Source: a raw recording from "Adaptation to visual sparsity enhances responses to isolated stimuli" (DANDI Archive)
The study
The authors image genetically targeted neurons of the Drosophila motion-vision pathways by two-photon microscopy while a living, head-fixed fly views light and dark patterns. They ask whether and how these neurons adapt to stimulus sparsity, that is, whether contrast changes are rare and isolated or dense.

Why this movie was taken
It is one of many recordings collected to compare cell types of the ON (brightening) and OFF (darkening) pathways; it was not chosen for what it shows and may be uneventful. L5 lamina neurons (ON pathway) express GCaMP6f (UAS-GC6f; R21A05-AD; R31H09-DBD), brighter when calcium rises. Female, 2-7 days old; one optic-lobe plane. Top: fluorescence. Bottom: difference from each pixel's clip median (grey none, white brighter, black dimmer). The clip covers 59.69 s, starting 4.8 min into a 15 min recording; 195 frames, each averaging 4 raw frames, about 0.31 s apart at the stated 13 frames/s (the file also carries a conflicting rate of 3). Background subtracted, smoothed, contrast fixed. Stimulus identity and times, and scale, are not recorded. Speckle is photon noise; paired black and white edges may be tissue motion; faint stripes may be stray stimulus light. Bleaching is not corrected.

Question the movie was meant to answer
Does calcium in L5 neurons change during visual stimulation, and if so when, where and in which direction?

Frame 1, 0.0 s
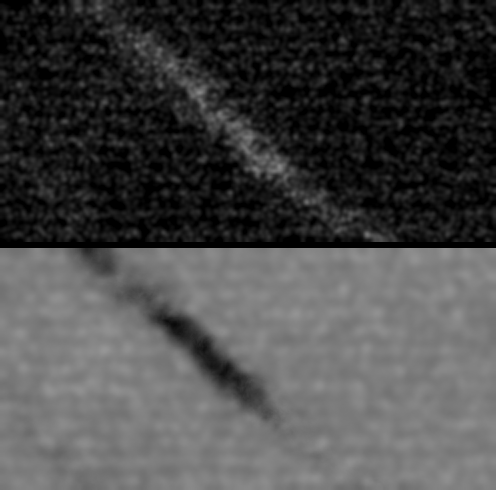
L5 neurons, one per visual column, are lamina monopolar cells whose axons run into the medulla and end in its outer layers and in layer M5. Neighbouring axons carry neighbouring points of the visual field, so the band crossing this plane is probably a row of terminals in a single medulla layer; which layer cannot be told. In other work, L5 receives much of its input from L1, which hyperpolarises to light and releases inhibitory glutamate. Brightening should therefore relieve L5 of inhibition, raise calcium and drive cholinergic output onto ON-pathway neurons such as Mi1. The experiment asks how that calcium follows contrast changes, and whether the response depends on how sparse they are.

At this moment a continuous central group of L5 terminals, plus a smaller group toward one end, holds less calcium than is typical for the clip: GCaMP6f there is well below the median, while the other end of the row sits near it. Bleaching would make an early frame brighter, and the deficit lacks the paired bright edge expected of sideways tissue motion, though a focus shift remains possible. Probably these columns are viewing a darker part of the scene, or are between responses; one frame cannot decide.

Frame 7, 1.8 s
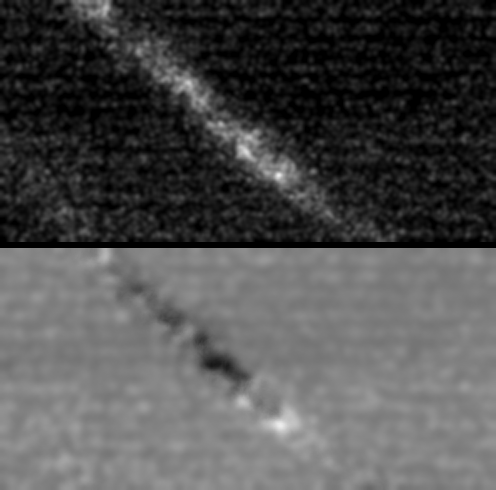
Calcium in the L5 terminals first kept falling, then rose abruptly along nearly the whole visible row. Over the first 0.3-0.6 s, the GCaMP6f deficit deepened and spread toward the ends, so the earlier frame probably caught the tail of a decline. Calcium then stayed low for about a second before recovering mostly between 1.5 and 1.8 s. Terminals past the central group now exceed the clip median, while central ones have risen but remain below it.

A near-simultaneous rise across many columns suggests a brightening that covers much of their visual field: L1 would hyperpolarise, release less glutamate and free L5 from inhibition. That route is inferred, since the stimulus time is unknown. The differences along the row could reflect local contrast or unequal gain between columns. A focus shift could also brighten the row, and fine paired edges at 1.8 s hint at slight movement, but sideways motion alone would not raise fluorescence along its length.

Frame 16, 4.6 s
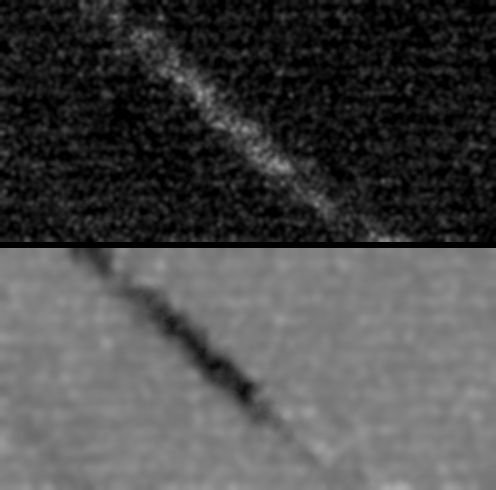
L5 terminals held most of the calcium gained at 1.8 s for about two seconds, then lost it gradually. Between 1.8 and 3.7 s GCaMP6f along the row stayed near 80-95% of the clip median, apart from one shared dip to about two thirds at 2.5 s, with most terminals close to the median again by 2.8 s. After 3.7 s calcium sank in steps to little more than half the median, leaving a nearly unbroken deficit at 4.3 and 4.6 s. Many columns therefore share rises and falls within a few tenths of a second, which GCaMP6f can follow.

The columns do not behave identically. At 3.7 and 4.0 s a small patch of terminals just past the central group stood well above the median while the central ones had already begun to fall, much as at 1.8 s; at 2.8 s that patch showed no such peak. Probably, changing contrast releases and restores L1 inhibition over groups of columns, with local differences in the pattern. Paired edges at 3.1 s indicate tissue movement, so focus shifts may contribute to the shared swings. Without stimulus times, neither repeated visual driving nor adaptation is established.

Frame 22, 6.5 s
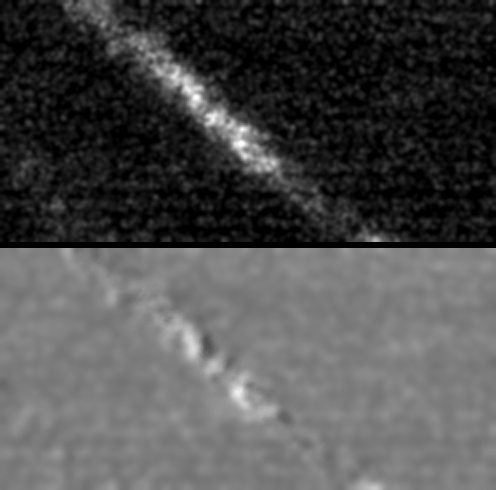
L5 terminals lost calcium for more than a second longer, then rebounded within two or three frames. From 4.6 to 5.8 s GCaMP6f along the row sank from about half to about a third of the clip median, until the row was dim along most of its length. Calcium doubled in the next frame, reaching about 70% of the median at 6.2 s, and exceeded the median across the central group by 6.5 s: a threefold rise in 0.6 s.

The central terminals now overshoot, whereas at 1.8 and 3.7 s they lagged the group beyond them, whose far end is only near its median this time. This weakens a fixed difference in gain between columns and favours input that varies from column to column over time. A slow sag followed by a shared, rapid rise would fit sustained inhibition from L1 in darkness, relieved by brightening across many columns, but the stimulus is unknown.

The dark edges beside the bright terminals at 6.5 s show that the tissue also shifted sideways. That explains some of the local pattern but not the rise along the row, which remains when the signal is summed across its full width; a focus change could still contribute.

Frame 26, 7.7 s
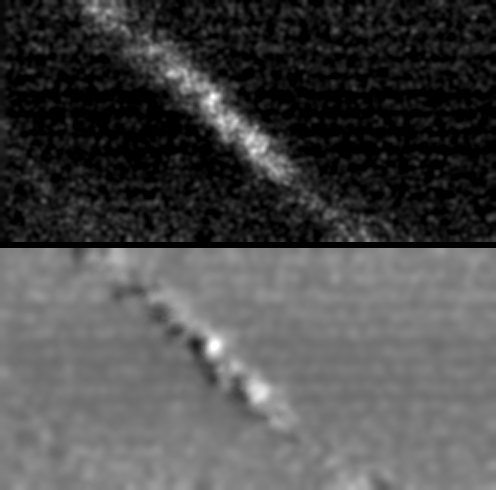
L5 terminals kept their overshoot only briefly, but they did not give up the calcium they had regained. At 6.8 s the GCaMP6f excess extended along most of the central group with few paired dark edges, about 17% above the clip median, which strengthens the reading of 6.5 s as more than sideways movement, though a focus change is still possible. By 7.1 s it had begun to ease, remaining strongest in terminals past the centre, and by 7.4 s bright and dark patches were mixed around the median. Calcium then levelled off at about 95% of the median, still more than two and a half times its low at 5.8 s. Probably the overshoot was a transient on top of a lasting release: L1 inhibition returned only in part, or the response relaxed to a plateau; without stimulus times these cannot be separated.

The bright spots at 7.7 s are not a new response. The terminals have a dark border along one flank and bright spots along the other, the reverse of 6.5 s, so the row has shifted the opposite way. Summed across the row's width, the signal did not change, so no calcium rise is hidden beneath that movement.

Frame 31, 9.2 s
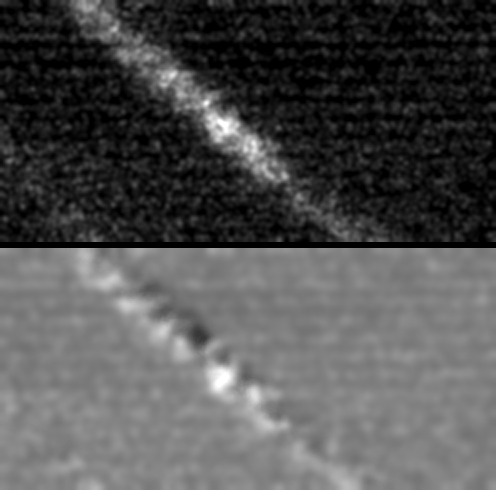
L5 terminals produced another calcium rise shared across many columns, and much of it came back after a one-frame dip. GCaMP6f was near the clip median at 8.0 s, climbed through the central group and beyond by 8.3 s, and at 8.6 s was about a third above the median along nearly the whole row, almost without dark borders. By 8.9 s it was back near the median. Because the excess follows the terminals rather than the surrounding tissue, stray light is unlikely, and sideways movement cannot brighten a whole row; a focus change still could.

This episode resembles that at 6.5-6.8 s, but started from near-median calcium instead of a prolonged low. A deep preceding deficit is therefore not needed for an overshoot. Probably a brightening across these columns briefly relieved L1 inhibition, though the stimulus remains unknown.

At 9.2 s the row has shifted sideways again, opposite to 7.7 s, so bright patches line one flank and dark ones the other. Summed across the row's width the signal is nevertheless about a fifth above the median, so calcium has probably risen again in the central terminals and those beyond; the brightness of the central spot itself is exaggerated by the shift.

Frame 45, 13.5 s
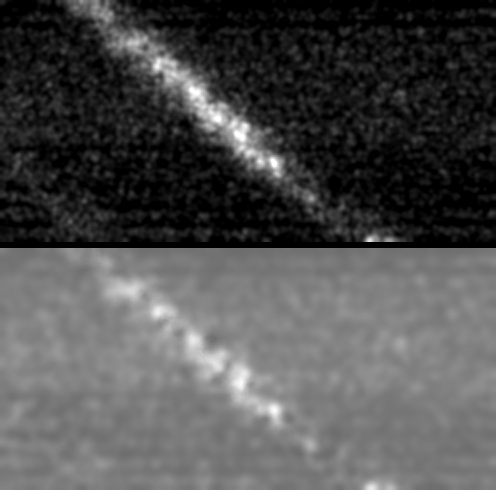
L5 calcium climbed to a higher working range, swinging between near-median and strongly raised levels without returning to the prolonged deficits of the first 6 s. GCaMP6f was well above the median along most of the row at 9.8 s and peaked near 145% of it at 10.2-10.5 s, confirming that calcium was already elevated despite the movement at 9.2 s. It eased through 10.8 s to the median by 12.0 s, then rose again in two pulses, one at 12.6 s and a second, after a dip at 12.9 s, at 13.2-13.5 s, both shared by the central terminals and their neighbours.

Probably many columns again saw brightenings that relieved L1 inhibition, with less sustained darkness between. A slower upward shift in L5 baseline is also possible, but stimulus times are needed to tell these apart.

At 11.4 s a dim core lies between bright flanks on a slightly broadened row, suggesting blur from tissue movement or defocus rather than local loss of calcium. At 13.5 s, a bright spot entering at the far end of the row hints at movement, but the rise peaked a frame earlier, along the whole row.

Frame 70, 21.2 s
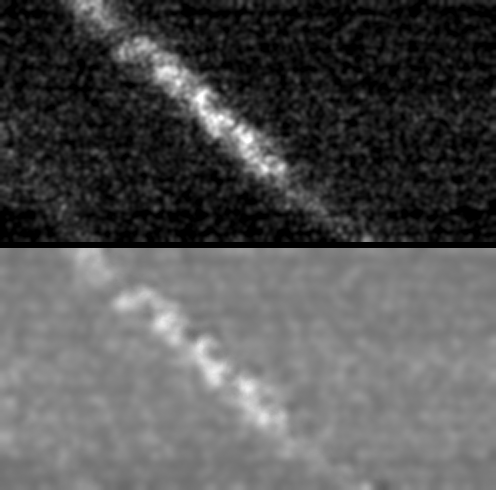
L5 terminals now sit at a raised calcium level, with smaller swings on top of it. In every frame from 13.5 to 21.2 s, GCaMP6f summed along the row exceeds the clip median, averaging about a third above it, and the deep deficits of the first 6 s do not reappear. The swings run from a weakest point of about 110% at 16.3 s to peaks near 150% at 15.1, 17.5 and 18.8 s, the last shared by the central terminals and their neighbours.

One brief drop was local: around 19.4 s the terminals past the centre fell below their median while the central ones stayed a quarter to a third above theirs, and by 20.3 s the two groups were level again. Those columns probably saw a short darkening the others did not, though the row was shifted slightly at that moment.

This strengthens the idea of an upward shift in L5 baseline; bleaching would push the other way. Probably L1 inhibition is weaker on average, because the scene is brighter or its contrast changes are arranged differently. A slow change within L5 or a focus drift could also produce it. At 17.2 s, dark borders along one flank show sideways movement, but the 18.8 s peak largely lacks them. Adaptation cannot be inferred without stimulus times.

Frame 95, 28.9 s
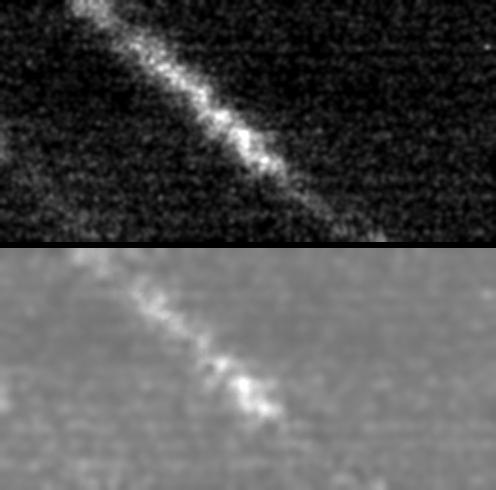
L5 terminals held their raised calcium for another 8 s, with modest swings rather than a return to the early deficits. The GCaMP6f excess thinned and became patchy at 22.5 s, rebuilt to about 150% of the clip median at 24.0-24.9 s, eased at 25.8 s, peaked again along the whole row at 26.8-27.1 s, and eased once more at 27.7 s. In no frame did the row fall below about 117%.

Twice the terminals past the central group outstripped the rest, at 25.5 and 28.9 s, by a third or more of the median. There the excess is broad and nearly free of dark borders, so it probably reflects more calcium in those columns; local focus could contribute. At 26.8 s the groups rose equally, so the lead is temporary.

The sustained elevation fits weaker average L1 inhibition, while the changing pattern along the row suggests contrast that differs between columns. Neither tells us whether L5 is adapting. The mean level matches that of the preceding 8 s, so bleaching is not eroding the signal on this timescale.

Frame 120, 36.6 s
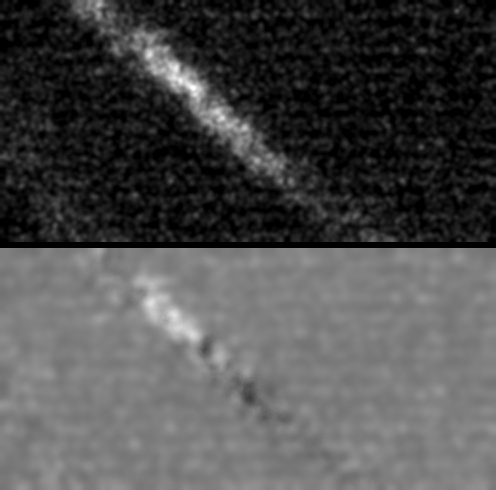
L5 terminals produced several strong shared calcium rises and then lost the excess unevenly. The GCaMP6f signal peaked near 150% of the clip median at 30.5 s, eased to about 117% at 31.4 s, close to the median past the centre, and peaked again at 32.6, 34.5 and 36.0 s, easing to about 125% between. The peaks came irregularly, 1.5 to 2.1 s apart. At 32.6 s the excess covered nearly the whole row with few dark borders, so sideways movement is a poor explanation, although a focus change could contribute.

From 36.0 s the excess drained within two frames. At 36.6 s the central terminals nearest one end are still a quarter above the median, but those past the centre have dropped about a quarter below it, the reverse of 28.9 s. Probably L1 inhibition had been easing repeatedly across many columns, then returned first where the scene darkened; tissue tilting or sliding along the row could also create this contrast. The elevated baseline is therefore no longer uniform, and columns again appear to follow separate inputs. One frame cannot show whether the baseline is ending, and adaptation remains untested.

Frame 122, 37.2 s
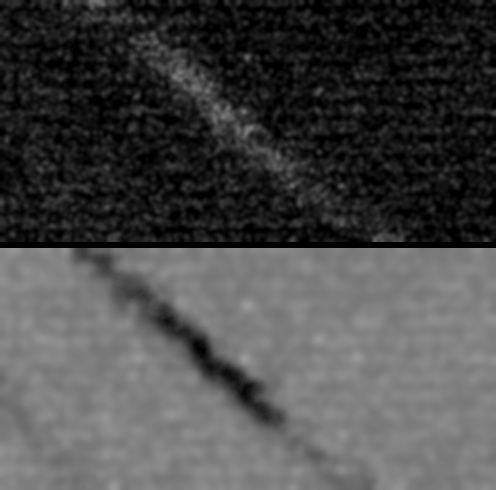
L5 calcium collapsed along nearly the whole row within about 0.6 s, breaking the raised level seen since 13.5 s. Terminals past the centre led by a frame: already about a quarter low at 36.6 s, they fell to a little over half the clip median by 36.9 s. By then the central terminals had dropped almost as far, to 55-70% of the median, so the whole row was falling together. By 37.2 s the deficit was nearly continuous through both groups, at less than half the median and about as low as at 0.0 s.

Probably a darkening swept or spread across these columns, restoring L1's glutamatergic inhibition and cutting calcium entry; the lag could equally reflect the centre's higher starting level. Bleaching is far too slow for this. The row has shifted slightly sideways, but no matching bright edge balances the loss. A focus change remains a serious alternative, because the fall is close to the limit set by calcium clearance and GCaMP6f decay. Whether the deficit lasts will help separate these.

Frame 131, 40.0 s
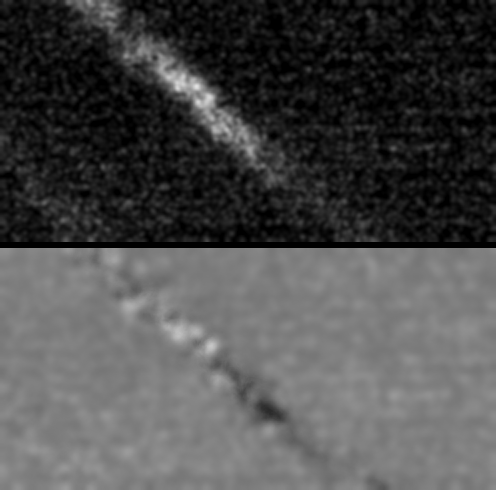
L5 calcium kept falling, stayed low for about 1.6 s, then recovered in steps that began in the central terminals. The GCaMP6f deficit deepened from just under half to about 30% of the clip median and held there until 38.8 s, spanning both groups without a bright flank, so the fall at 37.2 s was not a momentary glitch or sideways movement. At 39.1 s the row as a whole doubled within one frame, but only the central terminals rose, to 65-75% of the median, and they reached it by 40.0 s. Those past the centre had not moved at 39.1 s and were still a third below the median at 40.0 s.

This resembles the low and rebound of 4.6-6.5 s, but that recovery was shared and took two or three frames, whereas this one is staggered along the row. It is also slower than the preceding fall, so GCaMP6f kinetics, which rise faster than they decay, do not set its pace. Probably L1 inhibition held these columns down during a dark period and brightening then lifted it column group by column group. A faint second strip of signal dimmed too, which fits shared drive to another L5 layer but equally a focus excursion.

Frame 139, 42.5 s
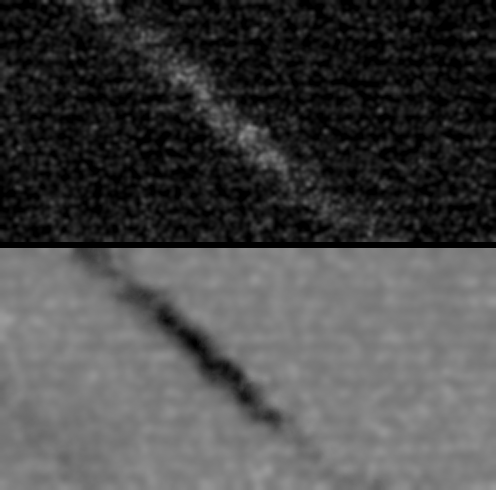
L5 calcium rebounded briefly and then drained away along almost the whole row, to about half the clip median at 42.5 s, not yet as deep as at 37.5-38.8 s. The recovery at 40.0 s was not steady: at 40.3 s the central terminals dipped by 20-30% of the median while the lagging ones held, so for a moment the row was nearly even. The lagging terminals then jumped past the median by 40.6 s, and at 40.9 s an excess spread through both groups. It was back near the median by 41.2 s, modestly low at 41.5 s, and deeply low by 42.5 s.

Because the lagging terminals joined the peak, and even led it, their delay was temporary, which argues against a lasting regional loss. Probably a brightening briefly relieved L1 inhibition, then darkness restored it; the staged decline over about 1.6 s could combine returning inhibition with calcium clearance and indicator decay. The row moves slightly sideways at 42.5 s, but no bright flank balances the loss. The second strip also fades, so a focus change remains possible. Repeated lows suggest the raised baseline has ended.

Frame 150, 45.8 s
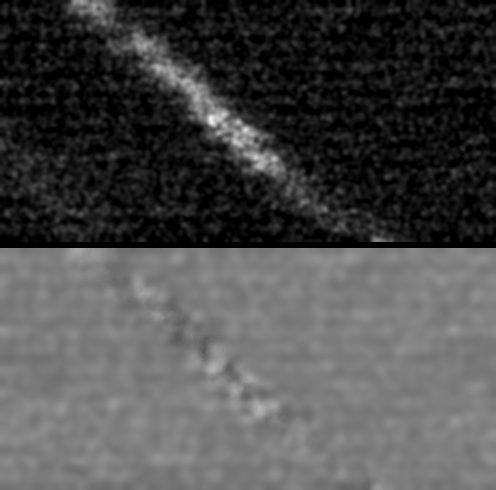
L5 terminals reached one of their deepest calcium lows, then recovered in two steps to a level near the clip median. From 42.5 to 43.1 s GCaMP6f fell further, to about a quarter of the median, until the row was barely visible, and it stayed there through 43.7 s. It then rose about two and a half fold in a single frame, to roughly 80% of the median at 44.0 s, with part of the central group lagging. Most terminals were still about a quarter below the median at 44.3 s, dropped again across both groups to half by 44.6 s, and returned near it at 45.2 s.

Probably a dark period kept L1's glutamate release high, and two successive brightenings relieved it, the first only briefly. A fall within 0.3 s is close to the limit of GCaMP6f decay, so a focus excursion could contribute to the 44.6 s dip and even to the deep low.

At 45.2 s the bright and dark flanks show sideways movement, so those spots are not an overshoot. At 45.8 s small patches straddle the median: calcium has recovered, without regaining the sustained excess of 13.5-35 s.

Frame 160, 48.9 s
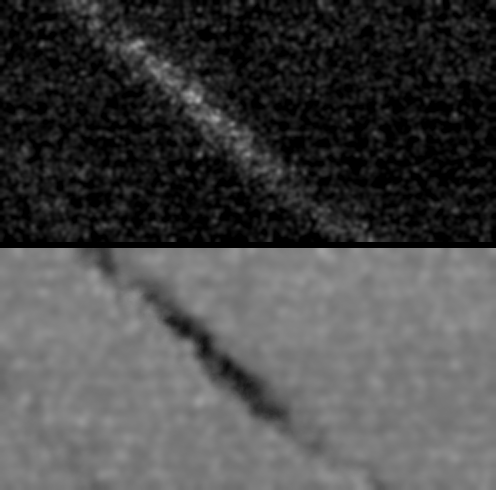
L5 calcium held near the clip median for about a second, then fell in stages to about half of it. Through 46.8 s, GCaMP6f along the row was a fine mix of bright and dark patches. By 47.4 s the central terminals had dropped below the median, and through 48.3 s the deficit stayed moderate and uneven. By 48.9 s it was nearly continuous, reaching the smaller group at one end, though only about half as deep as the low at 43.4 s left the row.

Probably L1 inhibition returned partially, then more strongly as the scene darkened across these columns. The late step, within 0.6 s, is far too fast for bleaching. The row has shifted slightly sideways, but only a faint bright flank accompanies the loss; a focus change still could contribute.

Background striping flares at 48.3 s but is equally weak at 46.5 s, when calcium is near the median, and at 48.9 s, when it is low. If the stripes are stray stimulus light, their strength does not follow L5 calcium, so they cannot serve as a record of when the scene brightened or darkened. Recurring lows reinforce that the raised baseline has ended.

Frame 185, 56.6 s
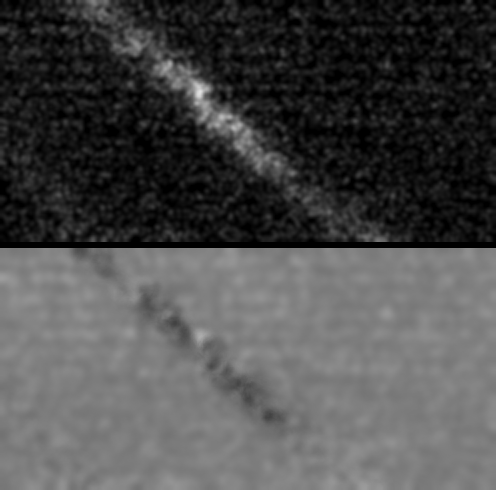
L5 terminals were at low calcium on average over this interval, but they kept producing brief shared rises, so the lows were troughs between responses rather than one continuous deficit. GCaMP6f along the row averaged a little under 60% of the clip median, with troughs at a third to a half (49.2, 51.7, 52.9, 54.2 and 55.7 s). Between them calcium rose at 49.5, 50.8, 52.3, 53.5 and 54.5 s, the last two reaching about 90% of the median. Each rise took one to three frames and was mostly gone within a second. By 56.6 s calcium has climbed again, leaving a shallow, patchy deficit.

The repeated rebounds show that bleaching does not explain the lows. In the troughs the same pattern of bright terminals can still be recognised along the row, which makes a lasting drift out of focus unlikely, though brief excursions could add to single dips. Probably L1 inhibition was stronger on average and was lifted briefly, about every 1.0-1.5 s, by brightenings across many columns; a slow change within L5 could also lower the baseline.

At 54.5 s and 56.6 s bright spots have dark neighbours, so the local pattern is partly movement, but the rise along the row is not. Adaptation still cannot be judged without stimulus times.

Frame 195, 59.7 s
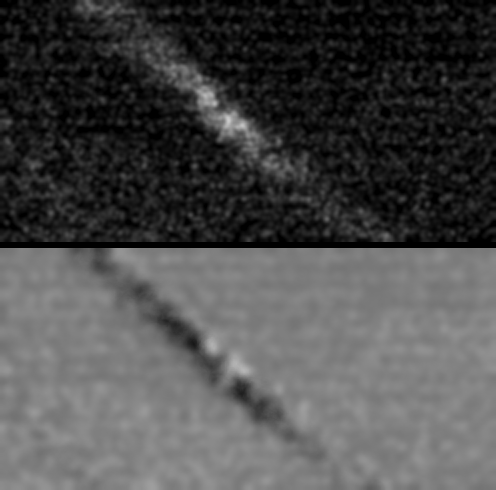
L5 calcium held the recovery of 56.6 s for one more frame, at about 80% of the clip median, and then lost it. GCaMP6f fell in stages through 57.2 and 57.5 s to a continuous low across the row, about 40% of the median, by 58.2 s. It rose partially by 58.8 s, mostly in the central terminals while those past the centre stayed low, and dropped again by 59.1 s. Probably darkening restored L1 inhibition and a brief, spatially uneven brightening eased it; a focus excursion could also produce the quick dip at 59.1 s.

At 59.7 s the terminals are brighter again, but bright spots on one flank against a longer dark strip on the other show sideways movement. Summed across the row's width the signal is back to about two thirds of the median, so some calcium has probably returned, without an overshoot.

Over the minute, L5 calcium apparently moves in both directions, in swings of one to two seconds shared by many columns, over a baseline that was low at first, raised from about 6.5 to 36.5 s, and mostly low afterwards. Visual drive is plausible, but without stimulus times neither it nor adaptation is shown.

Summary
L5 neurons relay each visual column's signal from the lamina to the medulla. In other work, brightening hyperpolarises L1 and reduces its glutamate release, which is thought to depolarise L1 targets; L5 is a cholinergic L1 target (PMC7034979), so its calcium should rise and excite ON-pathway neurons. Here, L5 terminals in one probable medulla layer fluctuated on two timescales. Calcium was low at first (about 30-50% of the clip median), held near 80-95% from 1.8 to 3.7 s, and sagged to a third by 5.8 s. It tripled by 6.5 s and then never fell below about 94% of the median until after 36.6 s, averaging about 130%, with peaks near 150% every one to three seconds (for example 18.8, 26.8, 32.6 and 34.5 s). Calcium then collapsed within about 0.6 s, by 37.2 s. Afterwards it averaged about 60%, with lows of 25-35% at 37.5-38.8, 43.1-43.7 and 51.7 s, a brief overshoot at 40.9 s and repeated short rises, some to about 90% of the median (53.5 and 54.5 s). At 59.7 s recovery was incomplete. Changing L1 inhibition probably contributed, but it was not measured; L5 also receives GABAergic C2 and C3 feedback synapses (PMC13211874).

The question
This movie answers the question partly. L5 calcium apparently changes in both directions along much of the terminal row. Increases are most convincing at 6.5-6.8, 8.6, 26.8 and 32.6 s, and decreases at 0.3-1.5, 37.2-38.8, 42.5-43.7 and 51.7 s, when most of the row shifts one way without a balancing opposite edge. At 7.7 s the bright spots are movement alone, because the signal summed across the row is unchanged; at 59.7 s movement is mixed with a partial rise. Focus changes could contribute to individual swings, least so late in the clip. Without stimulus identity or times, none of these changes can be assigned to brightening or darkening, and neither visual drive nor adaptation to sparsity can be judged. The background stripes do not help, since their strength does not follow the calcium.

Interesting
First, the L5 baseline stayed raised for about 30 s, then became mostly low. This could reflect a change in scene statistics, behavioural state or neuromodulation. Focus drift is less likely for the late low phase, because the same terminals remain recognisable; it is less certain for the first few seconds. Another fly's L5 recording also alternates between raised and low periods, and a third fly's gives large, regularly spaced pulses from a steady low level, as a timed stimulus would; stimulus times are missing there too. Confidence that the signal shifted is high; confidence in a biological cause is moderate. Co-expressing a calcium-insensitive red marker and tracking stimulus and locomotion would separate these.

Second, neighbouring groups of terminals changed rank: those past the centre led at 1.8, 25.5 and 28.9 s, the central group at 19.4, 36.6 and 39.1-40.0 s. L5 columns may be following local contrast rather than differing in fixed gain. Confidence is moderate to low because the tissue moved. Mapping receptive fields after motion correction would test it.

Third, L5 calcium fell in sustained lows and sometimes recovered within one or two frames (1.8, 6.2-6.5 and 44.0 s), though at 39-41 s recovery was staggered. This suggests a tonic level that inhibition can reduce as well as release. Confidence is low to moderate, since indicator kinetics and focus also shape these traces. Timed light and dark steps, with L1 silenced or its glutamate receptors on L5 knocked down, would test it.

